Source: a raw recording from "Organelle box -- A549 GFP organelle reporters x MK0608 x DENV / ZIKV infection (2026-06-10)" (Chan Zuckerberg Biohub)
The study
Live human A549 lung adenocarcinoma cells, each well with one GFP organelle marker and one mCherry virus reporter, are filmed with or without dengue or Zika virus, and with MK-0608 (a chemical inhibitor of viral genome replication) or its solvent DMSO. The collection allows organelles and reporter to be compared across these arms.

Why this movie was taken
It is one of 16 fields of the dengue plus 30 uM MK-0608 arm; fields of a well may overlap and are not independent replicates. Top left: GFP-TOMM20 (mitochondrial outer membrane), maximum projection that may not span the cells' depth. Top right: label-free phase, one plane. Bottom left: mCherry reporter pAL40, a dengue infection sensor; from general knowledge, such sensors sit in the endoplasmic reticulum and move into the nucleus once cut by viral protease. Bottom right: merge, GFP green, mCherry magenta. Spinning-disk confocal, 0.352 µm per pixel. Four frames, at 0, 6, 12 and 18 h after the first; filming began a few hours after virus was added (exact delay and dose not given). Cells can move, divide or detach unseen between frames. Fixed contrast, gamma 0.7, brightest parts can saturate; no bleaching, drift or focus correction.

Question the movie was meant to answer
With virus and MK-0608 both present, do the sensor's distribution and the mitochondria change over 18 h, and if so in which cells and when?

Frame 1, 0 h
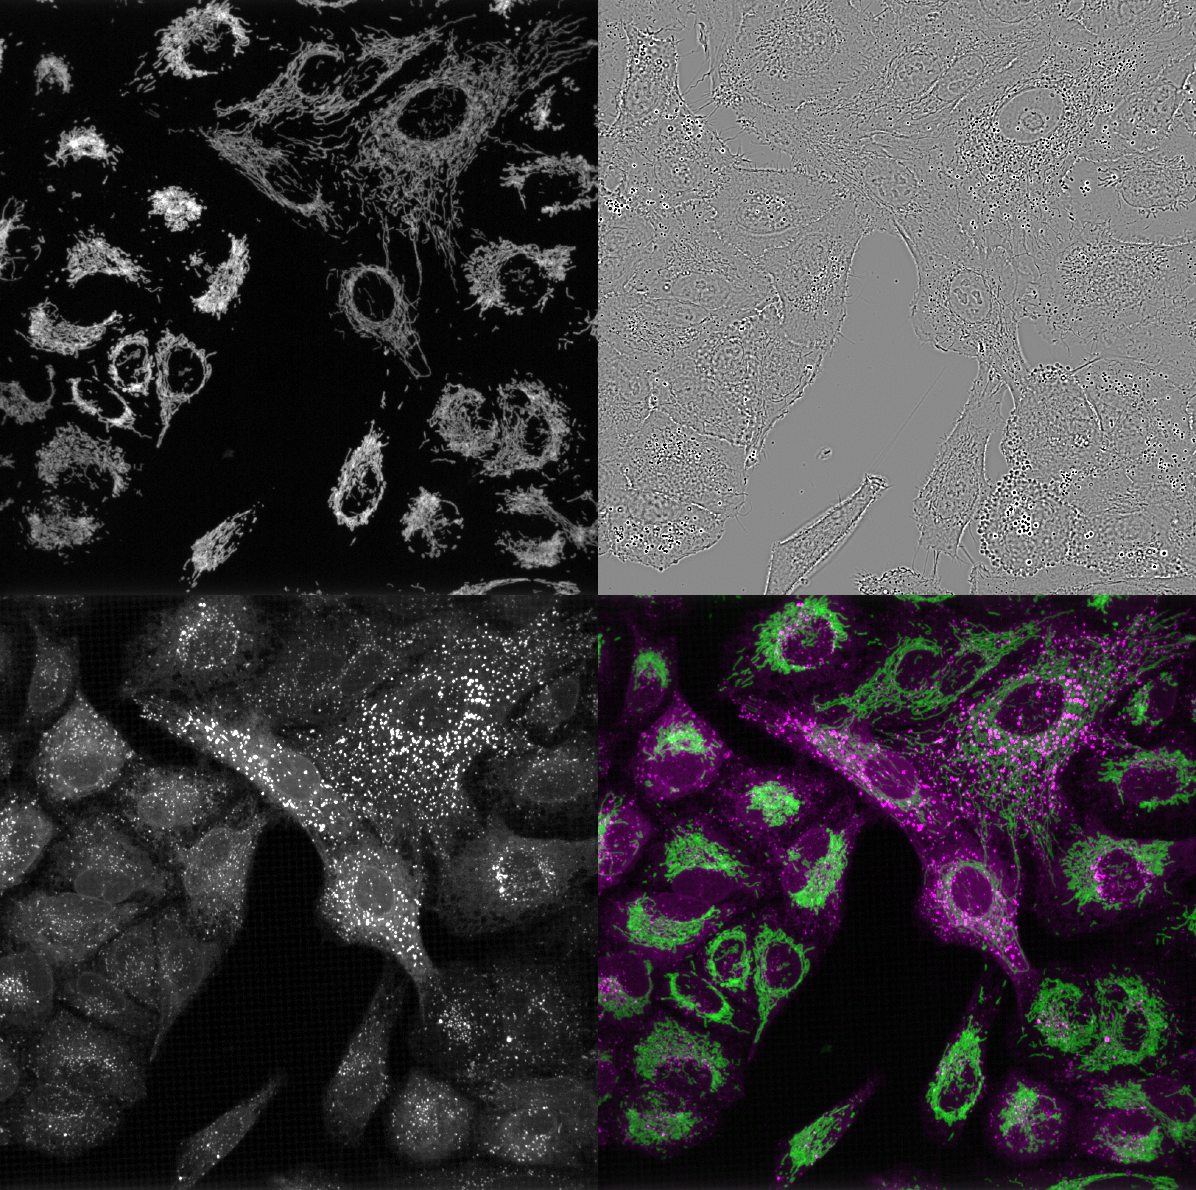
These A549 cells carry two readouts of dengue infection. GFP-TOMM20 marks the mitochondrial outer membrane, while the mCherry sensor probably stays tethered to the ER until the viral NS2B-NS3 protease frees it to enter the nucleus. Dengue translates its incoming genome at the ER, then copies it with the NS5 polymerase. MK-0608, known from other work as a nucleoside analogue that stops that polymerase, should spare entry and the first translation but prevent amplification, leaving little protease to cut the sensor. The film tests whether that holds for 18 h.

At this start the cells look healthy: they are spread and adherent around a cell-free gap, and their mitochondria form thread-like networks. The layout differs between neighbours, from long filaments across the largest, most spread cell to dense caps beside the nucleus in compact cells. Sensor level also varies widely; three neighbouring cells above and beside the gap carry the brightest, largest puncta, possibly reporter accumulating in lysosomes or aggregates, since mCherry resists acid degradation.

Several nuclei already hold diffuse sensor, roughly matching or slightly exceeding their cytoplasm, including in the bright cells bordering the gap. This could be background leakage, expression level or early cleavage; one frame cannot separate them, so each cell's later nuclear-to-cytoplasmic balance matters more.

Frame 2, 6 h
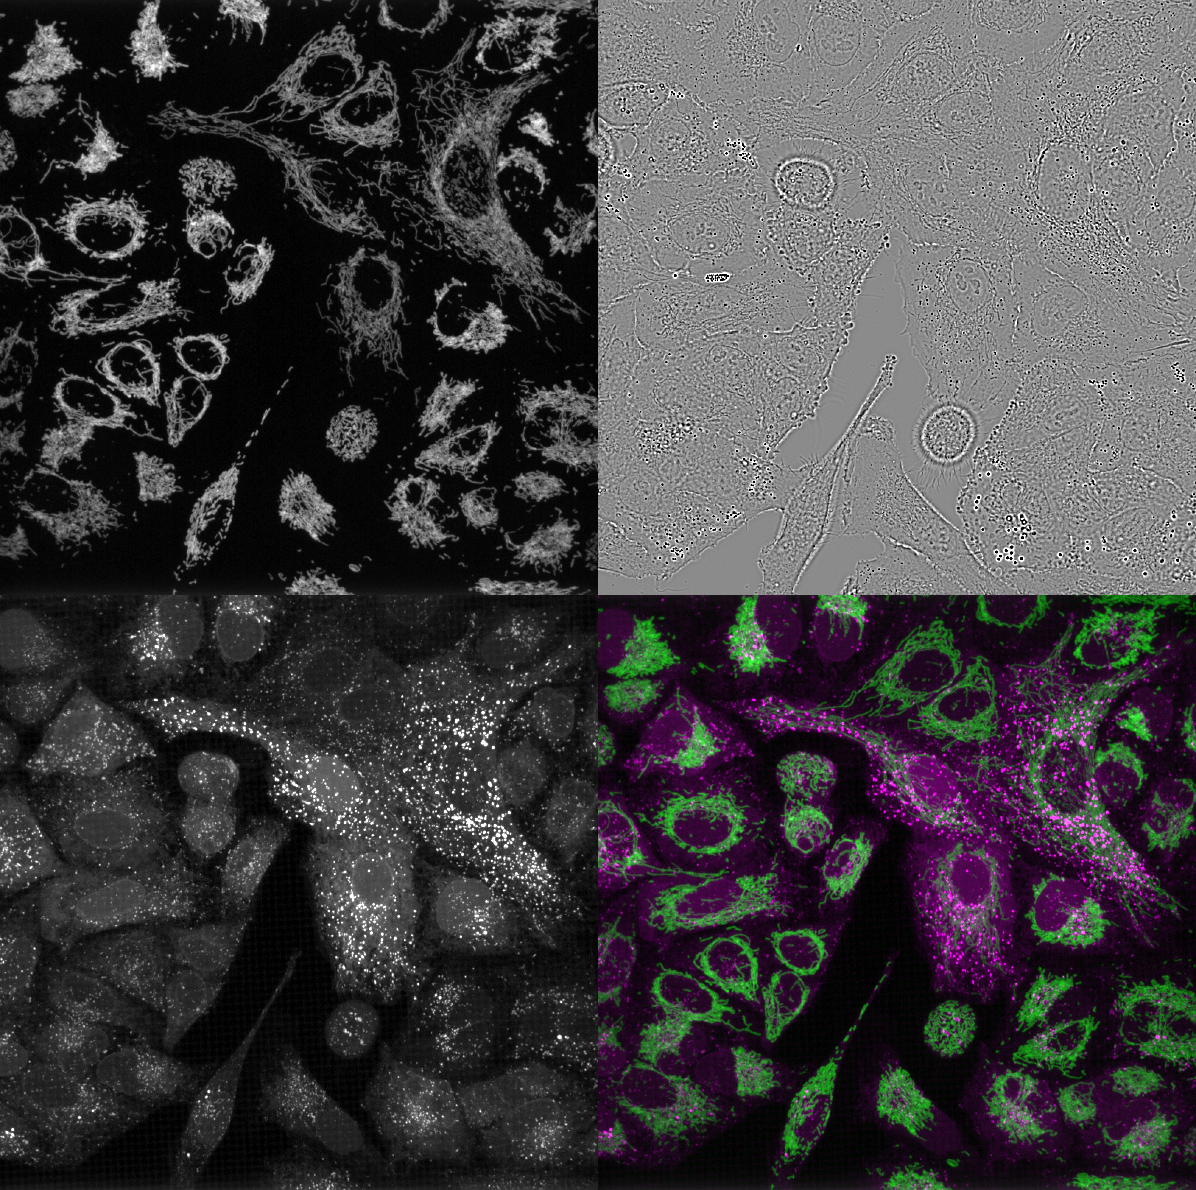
The A549 cells are still moving and probably dividing, with no clear sign of productive infection. Two have rounded up, one above the gap and one at its edge, and a third is cut off by the edge of the field. The one at the gap is ringed by fine retraction fibres, and TOMM20 in both whole ones marks short, separate threads spread through the cell body. This fits mitosis, when, from other work, CDK1 activates Drp1 to divide mitochondria; without blebbing, early death is less likely. Sensor localisation cannot be read in these two, because nuclear envelope breakdown would mix the compartments.

Flat cells keep filamentous networks, several now ringing the nucleus rather than capping one side, and the largest cell has drawn its network out along a new long axis. Neighbours have narrowed the gap.

The sensor shows no field-wide move into nuclei: in 29 measured cells the median nuclear-to-cytoplasmic ratio is about 1.1, close to uninfected fields of the collection. The brightest cells keep their puncta. A few nuclei, including two at the upper edge, exceed their cytoplasm, but modestly. In two dengue fields given only DMSO, about 70% of measured nuclei are already more than twice as bright as their cytoplasm, so MK-0608 is probably holding the response back, though a lower infection dose in this well would look the same.

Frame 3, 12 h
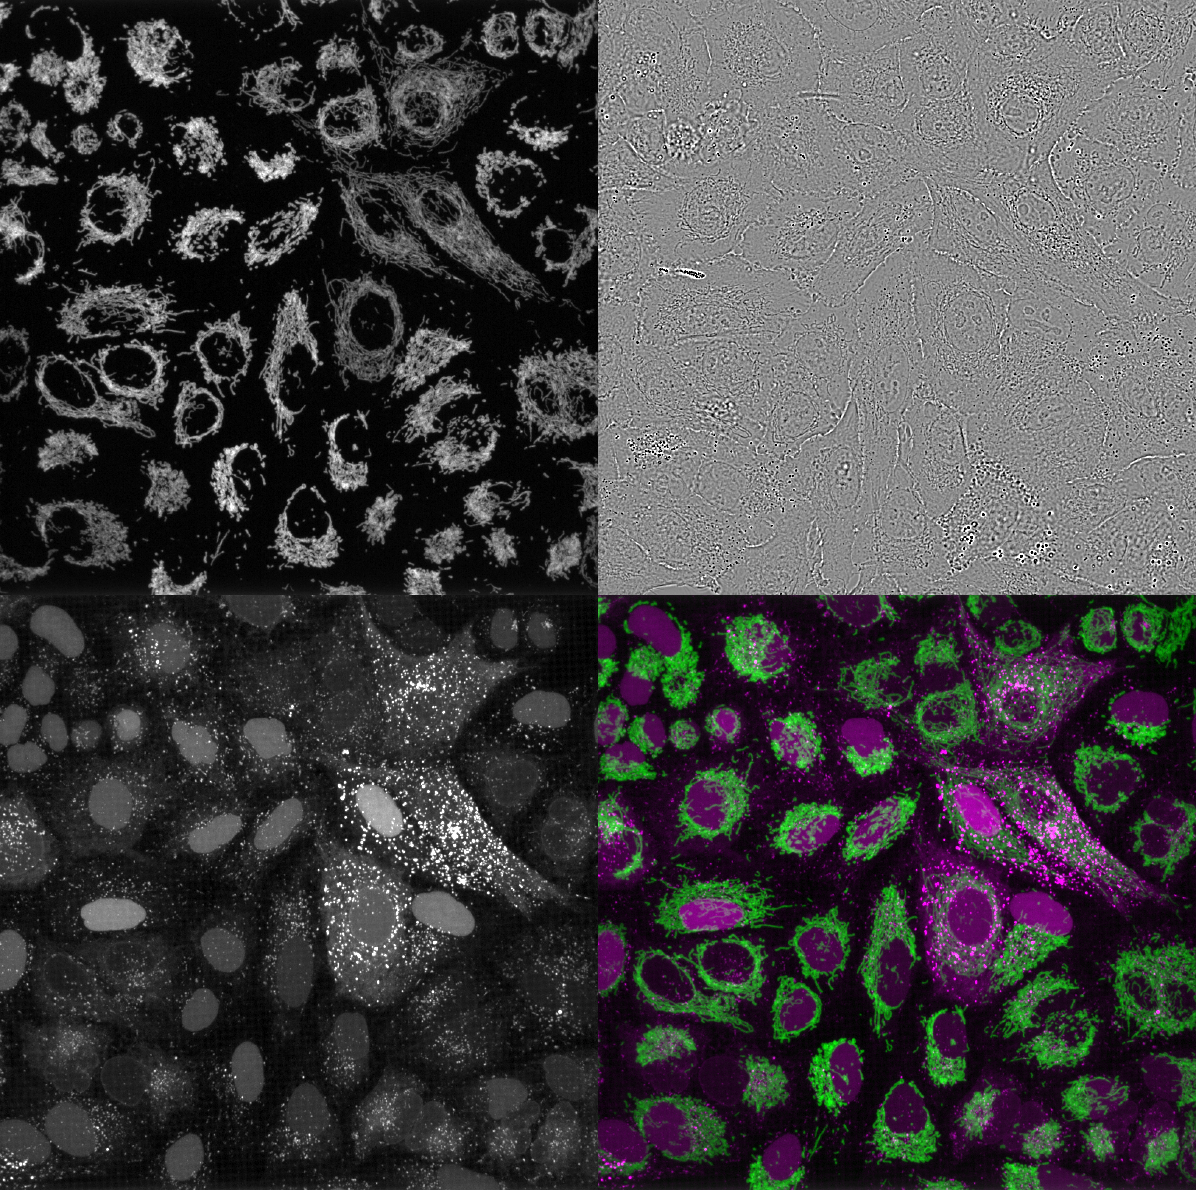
The sensor has now moved into the nucleus in many A549 cells, the change expected once dengue NS2B-NS3 protease frees it from the ER: 25 of 44 measured nuclei are more than twice as bright as their cytoplasm. The elongated cell left of the former gap, which has hardly moved, had diffuse sensor at 6 h; now its nucleus is nearly three times brighter and its cytoplasm has dimmed by half, arguing for relocation over simply more expression. One puncta-rich cell has also switched while its bright neighbours have not, and the ring-networked cluster has split, two cells switched and two not. Infection therefore probably progresses cell by cell. Uninfected fields, with the drug or with DMSO, show no such shift, so drug or stress effects alone are unlikely. Viral protein is apparently being made despite MK-0608, either because the block is incomplete or because translation of incoming genomes suffices.

Mitochondria are short and stubby in several sensor-positive cells, but the elongated, puncta-rich and switched ring-networked cells stay filamentous, and some sensor-negative cells look fragmented, so the two do not go together. Two puncta-rich cells now lie where the largest cell was, which probably divided. The earlier rounded cells are no longer seen in place, small rounded cells have appeared in the upper-left group, either fresh from division or dying, and spread cells have closed the gap.

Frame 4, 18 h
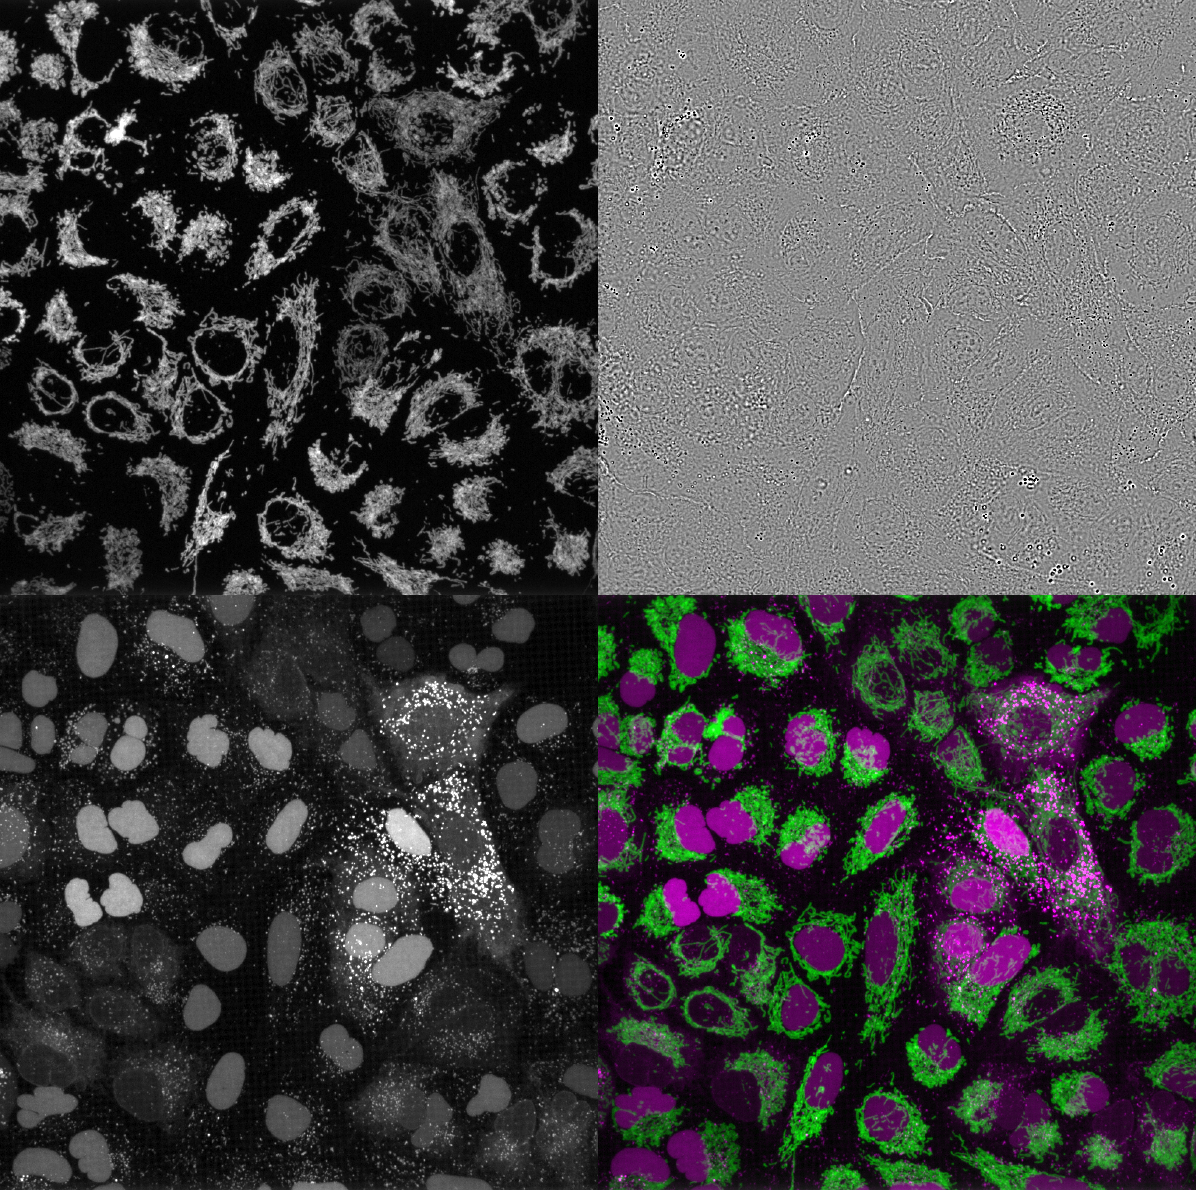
Sensor keeps accumulating in A549 nuclei, so its release from the ER appears sustained: 43 of 54 measured nuclei now exceed twice their cytoplasm, and the median ratio has risen from about 2.4 to 5.5, consistent with continuing NS2B-NS3 cleavage despite MK-0608. The response is still uneven. Two puncta-rich cells stay unswitched, and in the ring-networked cluster the two positive cells have strengthened while the two negative ones seem to have become four, still negative.

Sensor-positive cells probably still divide. Paired bright nuclei now sit where the elongated cell and another positive cell were, and the large puncta-rich cell beside the former gap seems replaced by two smaller cells with equally dim TOMM20. Both probable daughters show nuclear sensor, though mitosis could also trap uncleaved or leaked reporter there. Many bright nuclei are notched or lobed, perhaps from recent division or from crowded perinuclear membranes. Dengue fields without the drug show the same shapes, so MK-0608 is not required for them.

Mitochondria are short and clumped in many positive cells, yet the strongly positive ring-networked cells keep long filaments, so fragmentation still does not track the sensor; compact, stubby networks are also common in uninfected fields. In the upper-left group of formerly small, rounded cells, one network has collapsed into a dense mass beside a divided nucleus, perhaps from stress or faulty division, but there is no widespread death. In dengue fields given only DMSO most nuclei had switched by 6 h, so the drug seems to have delayed the response here rather than prevented it.

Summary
These A549 cells pit dengue's first round of translation at the ER against MK-0608, which should stop genome copying. The sensor reports viral protease: once cut, it should leave the ER and enter the nucleus. At 0 h the cells were spread and healthy, with varied mitochondrial networks, and nuclear sensor roughly matched cytoplasm. At 6 h rounded cells, probably in mitosis, contained short, separate mitochondria; only a few nuclei modestly exceeded their cytoplasm. By 12 h cells had filled the gap and 25 of 44 measured nuclei were more than twice as bright as their cytoplasm, clearest in the elongated cell left of the former gap, whose cytoplasm dimmed. By 18 h this held for 43 of 54, with stronger ratios, while two puncta-rich cells and part of the ring-networked cluster stayed unswitched. Paired nuclei suggest that both switched and unswitched cells still divide. Mitochondria were short and clumped in many cells, but no more so in switched than unswitched ones, and death was not widespread. Viral cleavage is the likeliest cause of the sensor shift: it was absent from uninfected fields, with or without the drug.

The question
Largely answered for the sensor. Its distribution clearly changes: comparing 6 h with 12 h places the main nuclear shift in that interval, and 18 h shows it continuing, in most but not all cells. A second field of this well follows the same course. In two dengue fields given only DMSO, about 70% of measured nuclei had already switched by 6 h, so MK-0608 seems to delay the response by roughly one frame interval rather than prevent it. That comparison rests on one well per arm and six-hour spacing, and an unequal virus dose could contribute. Mitochondria show no change tied to the sensor: at 12 and 18 h some strongly positive cells keep long filaments or rings, some negative cells look fragmented, and compact networks are common in uninfected fields, so crowding, division and cell-to-cell variety are enough to explain them. Many cells remain untracked.

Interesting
1. The puncta-rich cells keep long mitochondrial filaments and dim TOMM20 throughout, and two, probably daughters of the largest cell, never switch despite abundant sensor. They may be a lysosome-rich state, or hold sensor where protease cannot reach it, or simply be uninfected; flatness or low GFP expression could also explain the dim TOMM20. Confidence is moderate for the pattern, low for the cause. LysoTracker and staining for viral NS3 would test it.

2. Many sensor-positive nuclei are notched or lobed at 18 h. Dengue fields without the drug show the same, and a few uninfected nuclei are lobed too, so the drug is not required. Expanded perinuclear membranes or recent division could cause it, and dim negative nuclei are harder to judge. Confidence is low to moderate; lamin and viral double-stranded RNA staining across all arms would help.

3. Adjacent nuclei often match: the pair replacing the elongated cell are equally bright, while two negative ring-networked cells seem to have become four negative ones. Daughters may inherit cleaved sensor and viral protein, or the lack of them, or mitosis may redistribute reporter. Confidence is moderate; imaging every 10 minutes with lineage tracking and an uncleavable sensor would separate these.

